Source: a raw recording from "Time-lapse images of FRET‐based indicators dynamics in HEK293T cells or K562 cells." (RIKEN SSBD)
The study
Clustered protocadherins are cell-surface adhesion proteins involved in neuronal self-recognition. Two HEK293T populations expressing mouse protocadherins that lack the intracellular domain, one with a FRET donor and one with an acceptor in the ectodomain, were mixed and imaged live 24 h later on an Olympus FV1000 confocal.

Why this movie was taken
It is one of a set of one-minute acceptor-photobleaching tests comparing original with optimized linkers and matched with mismatched pairs. Here the pair is matched, with optimized linkers: γB2 with mTurquoise2 in EC1 and γB2 with Venus in EC5. Top, cyan: donor (405 nm excitation). Bottom, yellow: acceptor excited directly at 515 nm, not a FRET channel. Both show the same 27.6 x 7.2 µm field in one plane, 0.046 µm per displayed pixel. There are 60 frames, about 1.04 s apart, 0 to 61.2 s. Between frames 10 (9.3 s) and 11 (10.4 s) a brief full-power 515 nm pulse was aimed at an undrawn 2.8 µm circle, about 72% from the left and 38% from the top of each panel. Images are lightly smoothed and enlarged 3x; contrast is fixed per channel, with no drift or fading correction.

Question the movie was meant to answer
Does donor signal in the targeted spot change after the acceptor pulse, as a test for FRET between the two cells' protocadherins?

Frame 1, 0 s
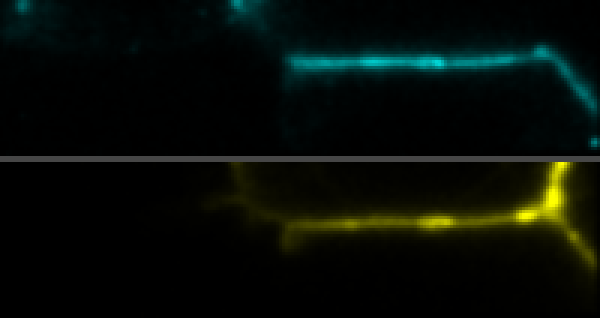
Two neighbouring HEK293T cells are holding an established adhesive contact built from γB2 protocadherin. From structural work, clustered protocadherins on opposing membranes bind head to tail through EC1–EC4, with each isoform strongly preferring its own kind, and cis contacts near the membrane help assemble them into larger arrays. That geometry should bring mTurquoise2 in EC1 of one cell close to Venus in EC5 of its partner. Without the intracellular domain, what is tested is ectodomain recognition.

Both proteins line the long shared contact and the oblique one branching from its end, while donor is faint on membrane elsewhere, as expected if trans binding traps it there. The enrichment is uneven: one patch is rich in both proteins, probably a dense cluster of trans complexes, and it lies at the site to be bleached. Venus also runs strongly up from the junction corner with no matching donor, so this is probably a border between two acceptor cells, with the donor cell below the long contact.

Colocalization at this resolution cannot show nanometre proximity. Destroying Venus will test that: if mTurquoise2 has been passing energy to it, donor emission should rise locally. For now the contact is unbleached, the baseline state.

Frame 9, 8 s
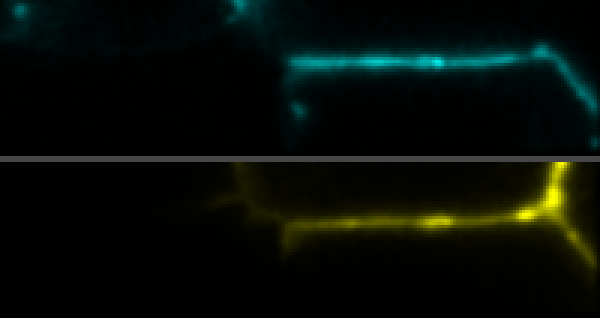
The adhesive contact holds steady before the pulse. Both γB2 proteins stay in the same patches along it, including the rich one about to be bleached, as expected if trans binding and cis packing restrain them over seconds. Donor at the target stays within its frame-to-frame flicker, giving a usable baseline. Venus dims slightly along the contact, probably because repeated imaging bleaches it.

The visible traffic is inside the lower cell. A small mTurquoise2-positive body emerges as a faint smear by 3 s, then sharpens and moves roughly 0.7 µm toward the contact by 8 s, staying near the cell's side edge. It is probably a vesicle carrying donor γB2, partly brightening as it enters the focal plane. Its lack of visible Venus supports the donor cell lying below the contact, although an acidic endosome could quench Venus more than mTurquoise2. Direction alone cannot separate delivery from endocytic traffic, and no fusion is seen. It is well away from the target, so it should not affect the FRET readout.

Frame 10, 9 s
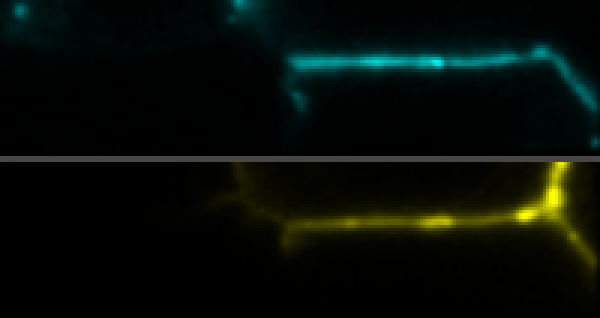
The contact is still at rest in this last frame before the pulse. Both γB2 proteins keep the same uneven distribution, and the target patch remains rich in mTurquoise2 and Venus, with donor there varying by only about 2% from frame to frame. This is the reference for the test: any later donor rise has to exceed that flicker and stay confined to where Venus is lost.

The donor-carrying body in the lower cell moves about another 0.5 µm toward the contact in one second, keeping its total brightness while stretching along its path. One step at this speed fits motor-driven transport along the cytoskeleton, as known for vesicles in other cells, but is too short to exclude random movement. The stretching could be a tubular carrier, two neighbouring vesicles or movement during the scan; the unchanged brightness argues against loss of cargo or a focal shift. It still lies short of the contact, with no sign of fusion.

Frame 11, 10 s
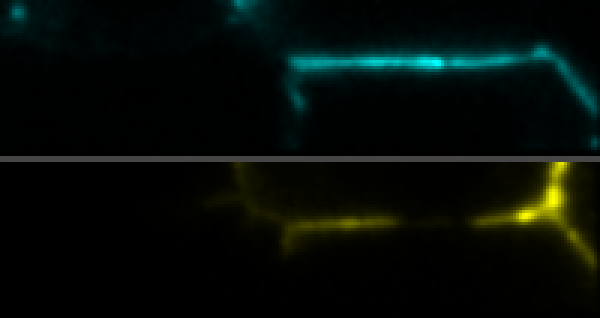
The pulse has destroyed about 90% of the Venus on γB2 in the targeted stretch, and the mTurquoise2 beside it brightens by about 24%, as expected if it had been passing energy to Venus across the contact. That is more than ten times its pre-pulse flicker, so even one frame shows a real change. The gain spans the whole bleached stretch, dense patch and thinner line alike, and follows the local Venus loss; on either side donor gains only about 3–6%, where spread of the pulse removed 10–15% of Venus. If it all reflects lost FRET, donors here had been giving up roughly 17–19% of their energy, an average that includes any unbound donor. Some gain could instead come from a cyan-emitting Venus product or from light-activated cyan donor, both reported for CFP/YFP pairs (PMC3072413).

Donor remains along the whole line, so the adhesion itself is intact. The Venus gap is 3.8 µm wide at half depth, broader than the aimed circle, with distinct edges about a second later, so little unbleached γB2 has moved in.

In the lower cell, the donor-carrying body is now a streak reaching toward the contact's corner, possibly a tubule or side membrane; fusion is not resolved.

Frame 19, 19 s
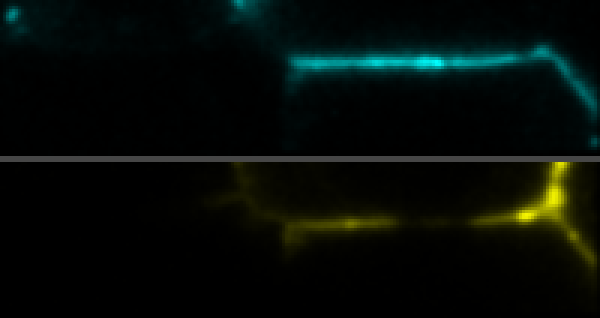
The contact stays in its post-bleach state, which strengthens the FRET reading. The mTurquoise2 in the Venus-depleted stretch holds at 22–26% above baseline for about nine seconds, so the gain is lasting. That fits γB2 ectodomains bound across the two membranes, with donors no longer losing energy to Venus. Persistence alone does not exclude a stable cyan photoproduct of Venus.

Venus in the gap climbs slightly, from about 8% to 11–12% of its former level within three or four seconds, then stops. The rise is similar from edge to centre rather than creeping in from the sides, so it is probably bleached Venus returning from a reversible dark state, a known effect in fluorescent proteins (PMC4169462), though a small fast-moving pool is possible. The gap's edges remain distinct. Freely diffusing membrane proteins would probably have blurred them by now, so most γB2 here is restrained. Trans binding and cis packing could do this, but the movie does not show which.

In the lower cell, the donor-carrying body pauses just short of 2 µm from the contact until 15 s, brightening a little, moves 0.3–0.4 µm closer by 16 s, and is gone by 17 s. Its compact shape now favours a vesicle over a tubule. It may have fused or left the focal plane; the corner shows no clear donor gain to prove delivery.

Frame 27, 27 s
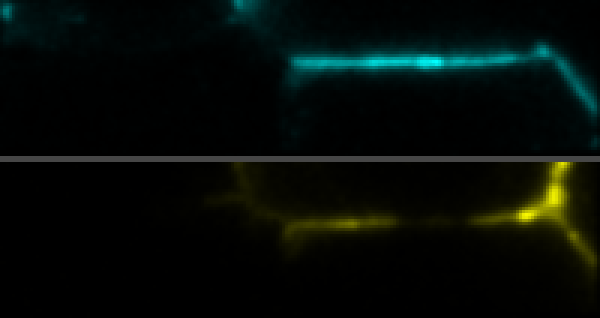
The contact stays in its post-bleach state, and the acceptor cell's γB2 appears nearly immobile. About 17 s after the pulse, Venus has not refilled the gap beyond the small early rise, and its edges stay distinct. Loosely diffusing membrane proteins would probably have spread across much of the gap by now. Flanking Venus dims from imaging, but relative to those flanks the gap holds at about 12–13%, so fading is not hiding much recovery. Ectodomain binding, in trans or in cis, could hold the protein; this movie cannot separate them, and the donor's steady pattern could hide molecular exchange. The mTurquoise2 gain holds at about 25% along the whole bleached stretch, consistent with lasting relief from FRET. The brightest patch within it was already a dense cluster, so brightness also reflects γB2 density and only the gain speaks for FRET.

The traffic is now in another donor cell, beyond the contact's far end. A small mTurquoise2 body appears at 20 s and travels about 2 µm away from the contact by 26 s, then fades and slows. That one-way run of roughly 0.3 µm/s suggests a motor-driven vesicle, though its cargo's fate is unclear. The earlier vesicle does not reappear, leaving fusion unresolved.

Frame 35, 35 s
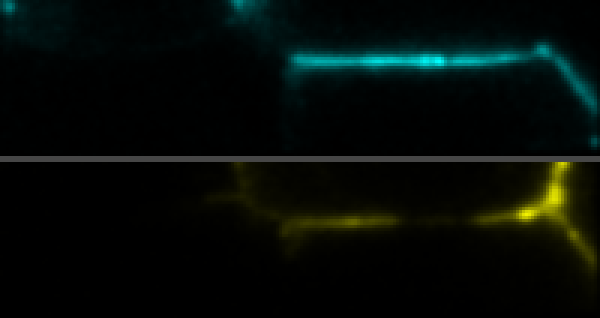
The contact remains in its post-bleach state, with the acceptor cell's γB2 still held in place about 25 s after the pulse. Venus has not visibly refilled the gap, whose edges have barely shifted. Membrane proteins diffusing at around 0.1 µm²/s, a typical rate for unanchored ones, would spread about 2 µm in this time, so most γB2 here is probably much slower. With the intracellular domain absent, a direct cytoskeletal anchor through that domain is ruled out. Ectodomain packing is a plausible restraint, since the related γB4 without its intracellular domain forms ordered arrays between HEK293 cells (PMC11830823). Whether it needs the partner cell is open: two mismatched contacts in this dataset keep similar Venus gaps.

The mTurquoise2 gain keeps its place and size within flicker, still consistent with lost FRET, though it adds no new test against a stable photoproduct. In the lower cell, a faint donor speck near the side edge moves about 0.8 µm toward the contact from 28 to 30 s, at roughly 0.4 µm/s along much the same path as the first vesicle, before blurring out. It is probably another small carrier on that route; no fusion is seen.

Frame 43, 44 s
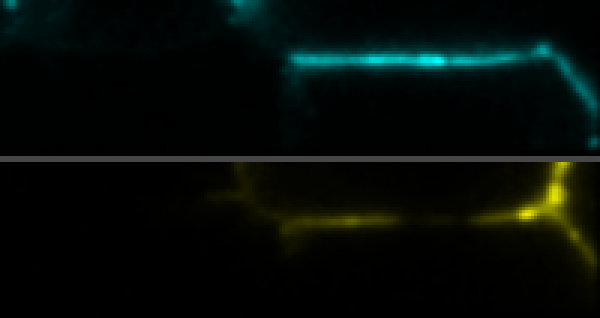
The contact stays in its post-bleach state about 34 s after the pulse, with the acceptor cell's γB2 still largely held where it was. Venus in the gap remains a faint remnant with no clear refilling, and the edges have hardly moved. Slow exchange of packed ectodomains remains a reasonable explanation, but nothing here separates trans from cis binding. The mTurquoise2 in the gap stays about 25% above baseline, consistent with lasting loss of FRET. Beside the gap, where imaging has by now faded about a quarter to a third of the Venus, donor has crept up by some 5–8%; a gradual loss of acceptor would do this too, so the flanks lean the same way.

The donor cell's traffic near the contact's far corner now appears to run both ways. One faint mTurquoise2 body shifts about 0.5 µm toward the contact from 36 to 38 s, then blends with signal at the corner. Another appears deeper in the cell at 39 s and moves roughly 1 µm away by 43 s, then stalls. These are probably vesicles, but dim. Outward and inward movement together weaken any reading of this traffic as simple delivery of γB2, and neither fusion nor budding is resolved.

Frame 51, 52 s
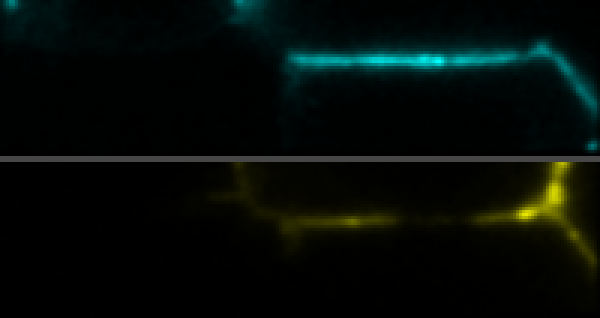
The contact stays in its post-bleach state about 42 s after the pulse, and the acceptor cell's γB2 is still largely held. Venus in the gap remains a faint remnant within flicker; one edge keeps its sharpness and the other softens only slightly. Blurring this far below half a micron means most of this γB2 spreads at no more than a few thousandths of a µm²/s. Repeated recapture by neighbouring ectodomains could slow it that much, though other obstacles at a tight contact could too. Allowing for imaging bleaching, any further return of Venus since the first seconds is at most about one or two percent of its original level. The mTurquoise2 patch keeps its brightness and place, its small changes in outline being flicker, so this interval adds nothing new on FRET.

In the donor cell, a very faint mTurquoise2 body near the side edge lingers about 2 µm from the contact, creeping perhaps 0.4 µm closer over eight seconds. That is far slower than the earlier runs, so it is probably a tethered or slowly wandering vesicle, with no fusion seen.

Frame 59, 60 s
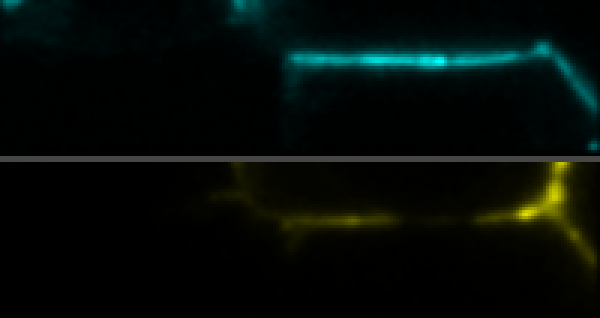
The contact ends the minute in its post-bleach state, with the acceptor cell's γB2 still largely held about 50 s after the pulse. Venus in the gap remains a faint remnant and its edges have hardly moved. Ectodomain packing may be the restraint, but two mismatched contacts in the same dataset also keep their gaps, so matched trans binding is not shown to be needed.

The mTurquoise2 patch stays about 24% above its pre-pulse level. A neighbouring stretch outside the deep bleach is also bright, but it was nearly as bright before the pulse and has gained only 5–10% while its Venus faded by a third or more. Donor brightness therefore partly reflects γB2 density, and the FRET evidence is the local gain at the pulse and its persistence. Mismatched contacts in the set gain only about 0–6% donor for a similar Venus loss, which makes a Venus photoproduct or light-activated donor unlikely as the main source. Trans-bound ectodomains holding donor near acceptor remain the best reading; an acceptor-only contact would complete the test.

In the donor cell, the faint body near the side edge wavers about 2 µm from the contact, then nearly fades by 60 s. Its earlier creep does not continue, which favours a tethered or wandering vesicle over delivery.

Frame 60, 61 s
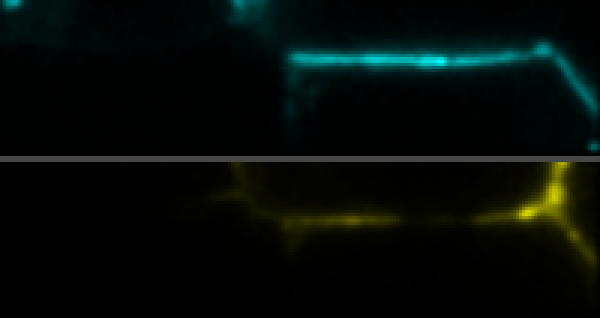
The contact shows no real change in this last second, so the movie ends in its post-bleach state, about 51 s after the pulse. Venus has still not visibly refilled the gap, and mTurquoise2 there remains about 24% above baseline, with only flicker along the line. The acceptor cell's γB2 therefore remains largely held, by a restraint this movie does not identify. The lasting donor gain still favours FRET between the two cells' ectodomains.

In the donor cell, faint mTurquoise2 signal reappears just inside the side edge as a small elongated smear, roughly 1.5 to 2 µm from the contact, with another weak spot on the edge itself. The near-fading at 60 s was therefore perhaps a focal shift or noise rather than loss of a vesicle. The smear could be the same body or a new one moving toward the contact, but one dim frame cannot show transport, and no fusion is seen.

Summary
HEK293T cells carrying γB2 ectodomains hold a stable adhesive contact throughout the minute. From structural work, matched protocadherins bind head to tail through EC1–EC4 (PMC5106212), which should bring mTurquoise2 in EC1 of one cell near Venus in EC5 of the other. Both proteins line the contact from 0 s, with a shared dense patch at the target, probably clustered trans complexes.

Between 9.3 and 10.4 s the pulse destroys about 90% of Venus in a gap 3.8 µm wide at half depth. Donor across that whole stretch rises about 24% at once and stays there to 61 s. Venus regains only 3–4% of its original level within four seconds, evenly across the gap and so probably by reversal of a dark state, then stops. The edges stay distinct, so the acceptor cell's γB2 is largely held in place.

Meanwhile donor cells move small mTurquoise2 bodies, probably vesicles: toward the contact until about 16 s and again from 28 to 30 s and 36 to 38 s, and away from contacts from 20 to 26 s and 39 to 43 s. No fusion is resolved.

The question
Yes. Donor in the targeted spot rises about 24%, more than ten times its pre-pulse flicker of 2%, in the first frame after Venus is lost, and holds for 51 s. The rise follows the local Venus loss along the contact; flanking donor gains only 3–6% at first. Corrected for those flanks, the apparent FRET efficiency is about 17%, averaged over bound and unbound donors. The flanks creep up to 5–9% as imaging fades their Venus, as lost FRET would also produce.

The controls agree. With similar Venus loss, a second matched γB2 contact gains about 28% and a matched chimera about 20%, while three mismatched contacts gain roughly 0, 1 and 6%. A cyan-emitting Venus product or light-activated donor (both reported, PMC3072413) should appear in mismatched contacts too, so neither is likely to be the main source. These are few contacts, one mismatched target has little donor, and no acceptor-only cell was examined. This movie alone cannot compare linkers.

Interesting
1. The acceptor cell's γB2 barely exchanges for 51 s despite lacking its intracellular domain, spreading at no more than a few thousandths of a µm²/s. Ordered arrays are a plausible restraint, since γB4 without that domain forms them between HEK293 cells (PMC11830823). But mismatched contacts also keep their gaps, with perhaps slightly more return, so matched trans binding may not be needed. I am confident of low mobility, not of its cause. Compare recovery at contacts and free membrane, with trans- or cis-interface mutants, over longer times.

2. Donor bodies travel both toward and away from contacts without visible Venus. They could be secretory or endocytic carriers. Vesicle identity is probable and direction of trafficking unknown; acidic quenching could hide Venus taken up from the partner. Test with Rab markers, surface-only labelling and a pH-resistant acceptor tag.

3. γB2 is patchy along the contact, and Venus is brightest at the corner and the border leading from it, where donor is weak or absent. Patches could be dense lattices, and that border an acceptor–acceptor contact. The unevenness is clear, but its cause is not: membrane folds could mimic clusters. Test with a neutral membrane dye, z-stacks and cis mutants.

